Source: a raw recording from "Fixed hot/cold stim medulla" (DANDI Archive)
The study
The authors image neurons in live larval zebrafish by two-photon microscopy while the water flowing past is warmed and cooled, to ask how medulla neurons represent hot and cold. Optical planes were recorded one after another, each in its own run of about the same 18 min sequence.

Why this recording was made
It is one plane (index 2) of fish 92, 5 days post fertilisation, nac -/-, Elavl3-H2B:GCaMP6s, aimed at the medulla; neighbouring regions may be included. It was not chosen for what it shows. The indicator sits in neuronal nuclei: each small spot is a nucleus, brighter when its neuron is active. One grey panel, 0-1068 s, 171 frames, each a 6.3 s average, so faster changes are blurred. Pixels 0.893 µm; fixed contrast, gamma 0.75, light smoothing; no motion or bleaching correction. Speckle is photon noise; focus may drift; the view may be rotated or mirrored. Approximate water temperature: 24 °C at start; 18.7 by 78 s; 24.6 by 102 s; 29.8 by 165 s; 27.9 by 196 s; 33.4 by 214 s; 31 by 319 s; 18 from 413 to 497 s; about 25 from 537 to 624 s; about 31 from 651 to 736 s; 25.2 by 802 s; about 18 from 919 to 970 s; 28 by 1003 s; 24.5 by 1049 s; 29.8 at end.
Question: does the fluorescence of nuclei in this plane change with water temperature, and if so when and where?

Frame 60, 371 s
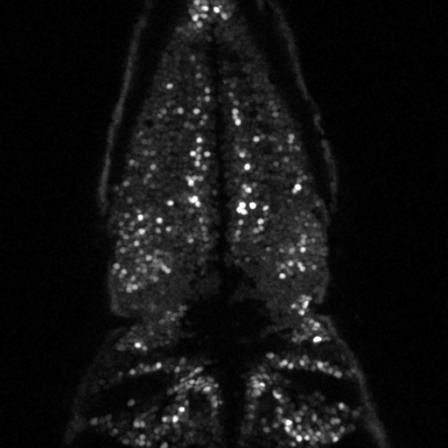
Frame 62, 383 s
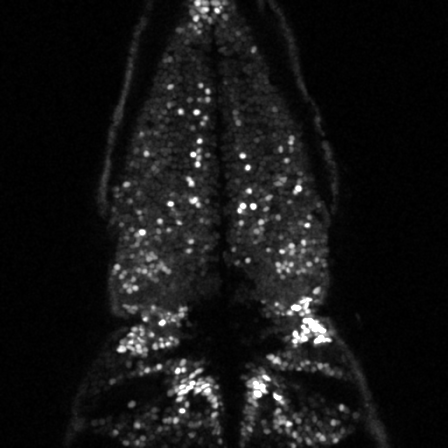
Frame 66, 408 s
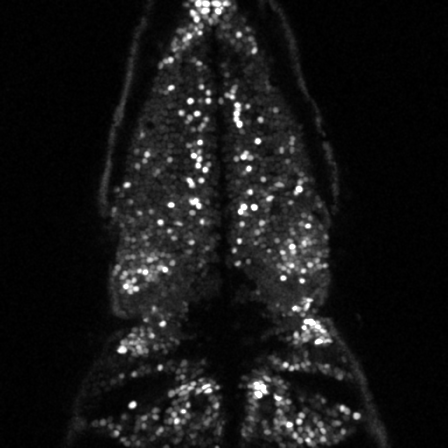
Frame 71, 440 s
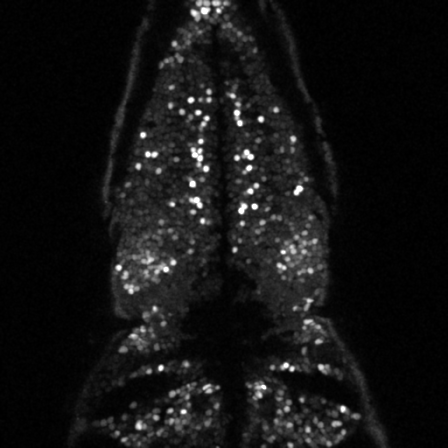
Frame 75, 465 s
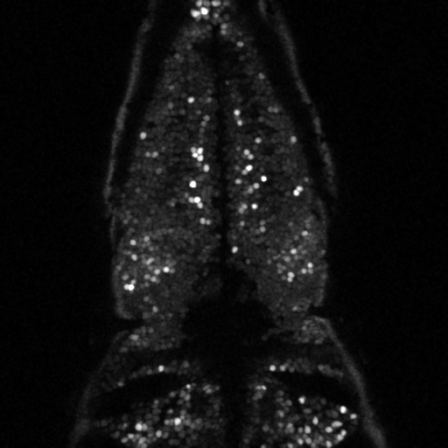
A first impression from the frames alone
Midline columns may be recruited in order: mid-medulla first, narrow-end members last in and first out. Seen: at 364 s only mid-medullary groups are up, and by 371 s the columns extend toward the narrow end. At 880 s mid-medullary nuclei lead, and by 911 s the columns extend. In decline, members toward the narrow end are lost most completely by 465 s, and an elongated narrow-end group on one side fades by 383 s, returns by 408 s and thins by 440 s while mid-medullary nuclei persist. At 515 and 986 s most survivors are mid-medullary. Inference: the column may hold a gradient of thresholds or adaptation, a spatial readout of cold drive similar to ordered recruitment in motor pools.

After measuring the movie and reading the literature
Cold cells nearest spinal cord join late, tire early
In two adjacent planes of one zebrafish larva, cold-activated hindbrain neurons nearest the spinal cord mostly switched on after those in the mid-medulla, and by the end of a long cold hold 29 of 32 had gone largely quiet while 33 of 58 mid-medulla neurons had not; a smooth ordered recruitment was not shown, and the cause is untested.

Tests the claim most needs could not be run: matched superficial planes in several fish, unclipped data, tail recording, and different cooling rates. In fish 90 the order was opposite in two pulses and agreed in one.

Cooling switches on two columns of nuclei flanking the midline of the medulla. The first reader thought they fill from mid-medulla toward the narrow, probably spinal, end and empty in reverse. I registered the movie locally, undid the display gamma and measured each nucleus.

The filling is partly right. In the first cooling narrow-end nuclei reach half response at 62 s against 44 s for mid-medulla (p=0.001); the last cooling points the same way (909 against 891 s, p=0.054). Narrow-end nuclei were later than the mid-medulla median in 14/14, 18/18 and 15/20 cases, but on one side the long pulse was reversed. The long pulse is also muddied by a synchronous burst at 365-371 s, when water was about 24-25 degrees. Just before it, 8/19 mid-medulla nuclei had begun to rise, against 0/18 at the narrow end. The narrow-end group that seemed to fade by 383 s had flashed with that burst, then rose again with cold.

The emptying is confined to the end of the long 18-degree hold: 3/18 narrow-end nuclei kept above 0.4 of their plateau, against 19/30 farther forward (p=0.0025). A few frames earlier the difference was not significant. This is decay in constant cold, not a response to rewarming, where the regions did not differ. Focus was slightly worse at the narrow end at that time, so it may contribute.

It is not one gradient. Nuclei rostral to mid-medulla are also late and brief, and within each region onset does not follow position significantly. I favour, at about 50%, two response types in different proportions. Evidence for two modes depends on the scale in this movie, so a smooth gradient remains open. Comparison with motor-pool recruitment is untested: neither cell size nor motor output is known. About 78% of nuclei also respond in a warming burst, so these are not pure cold cells.

The neighbouring plane of the same fish repeats the onset order in two of three pulses and the persistence difference (0/14 against 14/28). Deeper planes run weakly the other way.

Averaging to 6.3 s blurs but would not create a regional delay; clipping could exaggerate it, yet among clipped nuclei of this movie it remains. The record reports nothing of this kind; the nearest paper opened, PMC12151342, does not address it in the parts read.

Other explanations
(1) Smooth gradient of threshold or adaptation, ordered-recruitment style, about 22%. For: onset rank vs y rho -0.35, p=0.016 for y<232; within-caudal persistence rho 0.44-0.45 (p=0.065, 0.046). Against: rostral nuclei late and brief; no within-compartment onset order; offsets not ordered on warming.
(2) Focus drift or tilt, about 13%. Focus moves with temperature. In the main movie the caudal focus index is lower late in the hold (0.63-0.55 vs 0.74-0.61, frames 79-83), exactly when persistence differs. In plane 1 it is a little lower caudally (0.69-0.71 vs 0.76-0.80, frames 79-81) and in the last cooling (0.53 vs 0.71 at frame 143). Against: those gaps are small beside 0/14 vs 14/28, and in the main movie both regions sharpen together before the last cooling.
(3) Movement- or arousal-linked bursts, about 10%: a real contributor at 365-371 s; about 78% of nuclei in both regions also respond to the warming burst at 144-151 s. Against as sole cause: order in pulse 1.
(4) Display clipping, about 5%: 26 of 74 nuclei saturate. Against: among clipped nuclei the extrapolated rise start differs in all three pulses (35 vs 61, 348 vs 364, 867 vs 884 s; p=0.001, 0.02, 0.035), in the main movie; in plane 1 the clipped-only comparison is not significant (p 0.19-0.51, 4-5 caudal cells). With amplitude as covariate the slope excludes zero in pulse 1 of the main movie and pulses 2 and 3 of plane 1, not in the other three.

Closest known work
Nearest paper opened: PMC12151342 (read in part), larval zebrafish thermoregulation. Same: organism, temperature coding, mixture of thermal and motor signals. Differs: behaviour at 25-28 degrees C; no order along medullary columns in the parts read. Left as new: only the regional difference in cold onset and persistence within these columns, in one fish. PMC5985529 (brain-wide heat circuit) and PMC10849091 (preoptic/habenula navigation): tried, not readable, so not compared. PMC10624821 (search opening only): transient ON thermal responses in Drosophila. PMC10545542 (opening only): locomotor recruitment of V2a neurons, a motor parallel only. Tonic versus phasic thermosensory cells are established knowledge in general.

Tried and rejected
Full-column monotonic order: rejected. Offset order common to all pulses: rejected in the main movie; in plane 1's last pulse offset order is even reversed by rank (rho -0.53 for y<232), with a late rise of caudal cells on rewarming. The 383 s fade as loss of cold drive: rejected. Extension to deeper planes: weakly opposite. Repetition in fish 90: opposite, opposite, same. Clipping as sole cause: not supported in the main movie, undecided in plane 1. Bimodality on a log scale: undecided in the main movie. Region limits were chosen after looking; many tests, p values uncorrected, nuclei treated as independent.
Not run, because the material is lacking: unclipped raw data, faster frames than the 6.3 s average, tail recording, cooling at different rates, matched superficial planes in more fish.

